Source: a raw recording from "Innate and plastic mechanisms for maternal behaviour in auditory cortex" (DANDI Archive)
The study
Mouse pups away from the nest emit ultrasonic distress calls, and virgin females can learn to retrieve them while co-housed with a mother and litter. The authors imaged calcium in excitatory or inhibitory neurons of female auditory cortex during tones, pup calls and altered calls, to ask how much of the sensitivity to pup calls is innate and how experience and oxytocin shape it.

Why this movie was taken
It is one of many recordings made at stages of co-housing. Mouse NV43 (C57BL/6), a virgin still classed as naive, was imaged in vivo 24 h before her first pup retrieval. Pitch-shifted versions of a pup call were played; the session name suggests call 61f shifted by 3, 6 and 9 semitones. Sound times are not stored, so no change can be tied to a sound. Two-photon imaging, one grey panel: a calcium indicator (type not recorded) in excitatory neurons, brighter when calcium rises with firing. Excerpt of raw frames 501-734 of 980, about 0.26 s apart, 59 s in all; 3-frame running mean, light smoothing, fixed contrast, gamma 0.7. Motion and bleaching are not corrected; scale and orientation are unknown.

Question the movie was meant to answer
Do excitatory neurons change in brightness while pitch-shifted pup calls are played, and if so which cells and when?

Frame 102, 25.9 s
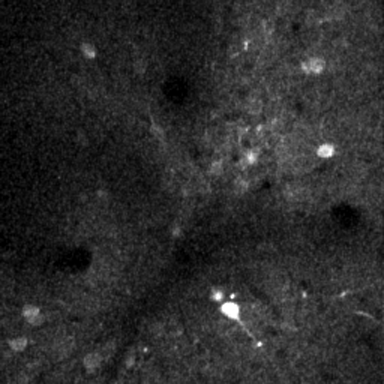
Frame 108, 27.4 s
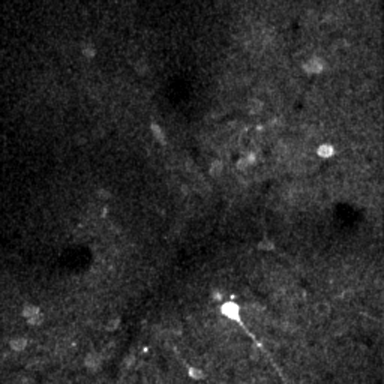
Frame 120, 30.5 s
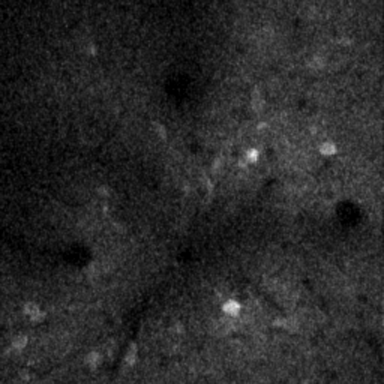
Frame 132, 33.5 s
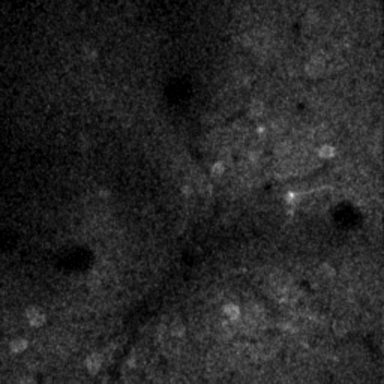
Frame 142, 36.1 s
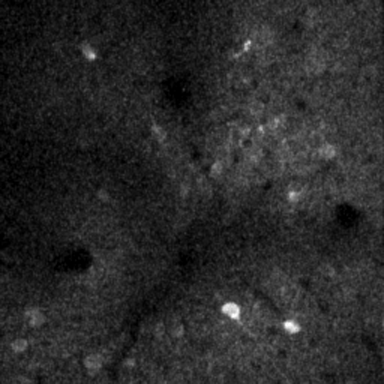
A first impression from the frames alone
Two separate cells join only the third and sixth shared volleys, as a repeating three-sound order would predict. Seen: the elongated neuron and mid-field processes brighten at all six ~10.2 s volleys, but in the sampled frames the upper-right soma and the ring beside the vessel are clear only around 26-27 s and 56.6-57.3 s, three volleys apart. The notes list the ring with all six events, and the sheets do not support that. Background: the session name suggests three shifts (3, 6 and 9 semitones). Inference: if the shifts cycled in fixed order, these cells may prefer one of them while the elongated neuron answers all. Two hits in six volleys can fall three apart by chance, so this is a hypothesis. A process or second cell just left of the upper-right soma is already bright at 22.5-25.3 s, before volley 3, and must be separated from it.

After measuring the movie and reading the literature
Two cells favour every third sound
In a virgin mouse's hearing cortex, one neuron answered strongly to only two of six sound-like bursts, three apart, and a neighbour answered all six but those two most, as many other spots did, which fits three sounds played in a fixed rotation.

The first reader proposed that two cells join only the third and sixth of six shared volleys, as a fixed order of three sounds would predict. One of the two cells fits that description, and the order is supported better by the rest of the field than by the cells.

After linearising and registering the clip, the upper-right soma gives 312, 345, 1694, 227, 191 and 3033 at the six volleys, with no off-volley window above 109. It is strong at 2 of 6 and weak, not absent, at the others. The bright object to its left is separate: it fires alone near 23 s and is silent at volley 6. The ring rises at 6 of 6, about 1.7 to 4.4 times more at volleys 3 and 6. It looked absent because a faint ring is hard to see in sampled stills. Nor are these cells special: 27 of 66 responsive spots have the same top two volleys.

Top responses three apart happen by chance one time in five per cell, so I tested the prediction on the rest of the field, with both cells masked. Pairing volleys three apart gave the best match of all 15 pairings in 4 of 5 pup-call movies and third best in the fifth. The joint p was 1e-5 to 3e-4 in the masked settings, 0.002 without this mouse, and 0.001 with volley-wide gain removed. The sweeps movie did not show it, but is an imperfect control because its responses decline. The main movie alone cannot do better than 1 in 15, and in one setting ranked 7th.

Some measurements went against the stronger reading. In another recording of the same field (034), both cells again have top responses three apart. But matching cycle positions between the recordings fails once these cells are masked (p = 0.86), so I do not claim that they prefer the same sound in both. Gain removal drops 034 to 9th, and in 078 only 13 of 47 spots pair three apart. Movie 0712 is not clearly on the 40-frame grid.

The averaging, smoothing and display cannot create a 120-frame recurrence; the short excerpt could mislead by chance. What is seen is unequal responses recurring every third volley. That they are sounds, and which pitch shift is preferred, is untested: sound times are not stored, the full 980 frames were unavailable, and the source paper could not be opened.

Biologically this is ordinary. Single-stimulus preference in layer 2/3 of mouse auditory cortex is reported in PMC11538960. What remains new is the setting, and the possibility of recovering sound order from frame number.

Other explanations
1. Chance from trial variability. Top two of six fall three apart by chance 3/15 = 0.2 per cell, so these two cells in this clip do not exclude it. Against: lag-3 structure without them and in other mice. For the cells' preference: about 0.25.

2. Volley-wide gain or arousal: weakly tuned cells rise most when the whole volley is large. For: volleys 3 and 6 are the brightest on average, 27 of 66 spots share those top two, the ring is graded, and gain removal weakens the lag-3 effect and drops 034 to 9/15. Against: elongated neuron smallest at volley 3, and lag-3 survives gain removal jointly. A sound can itself drive a larger volley, so gain and preference are not separable here. As sole cause 0.15; as contributor likely.

3. Leakage from the left neighbour. Excluded for the main peaks (silent at volley 6, peaks before volley 3). It may add to the upper-right value at raw 760 in 034, where the neighbour gives 2325.

4. Processing or movement. The 3-frame mean and smoothing blur onsets by about a frame and cannot create recurrence at 120 frames. The gamma display was inverted; frames were registered; empty spots do not follow. The excerpt's six volleys could mislead by chance (rival 1). Depth motion was not measured. <0.03.

5. Random sound order. Disfavoured by the joint lag-3 test, about 0.1.

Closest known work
Nearest opened: PMC11538960 (passages), two-photon imaging of mouse auditory cortex L2/3, P12-P21. Its L2/3 cells were mostly selective for one stimulus among syllables or tones. Same: single-sound preference in L2/3 calcium imaging. Different: young anaesthetised mice, natural syllables. Left as new: only the setting (pitch-shifted pup calls, virgin before first retrieval) and recovery of a probable sound cycle from frame numbers.

PMC4073926 (opened, passages): rat A1 neurons respond reliably and selectively to subsets of USVs. Different: electrodes, rat, temporal transformations.

PMC8387235 (opened, passages): virgin co-housing; auditory-cortex pup-call responses rise before first retrieval. No pitch-shift selectivity in the passages read.

PMC5830453 (not opened; abstract opening only): responses to natural sounds can be sparse and differ between neighbouring neurons.

PMC7677212 (source): could not be opened.

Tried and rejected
Ring joining only volleys 3 and 6: rejected, 6 of 6. Two cells as exceptional: rejected, 27 of 66 spots share their top two volleys. Same sound preferred in 034 and main: field-wide p = 0.86 without the two cells; withdrawn. An earlier same-class r of 0.15 against -0.07 included the two cells and did not survive masking. Elongated neuron as universal responder: true in the main clip only; in 034 nearly silent (50, 51) at 2 of 5 volleys, three apart. Gain as sole cause: not excluded. Sham windows: lag-3 still significant at +12 frames (p = 0.0018), when responses have not fully decayed; 0.07-0.20 at +16 to +24. Sweeps as control: imperfect, responses decline steadily; rank 10/15, 5/15 after detrending. 0712: volleys not clearly on the 40-frame grid; ranks 1-5 of 15, though 53 of 56 spots share volleys 1 and 4. 078: only 13 of 47 spots three apart, near chance.

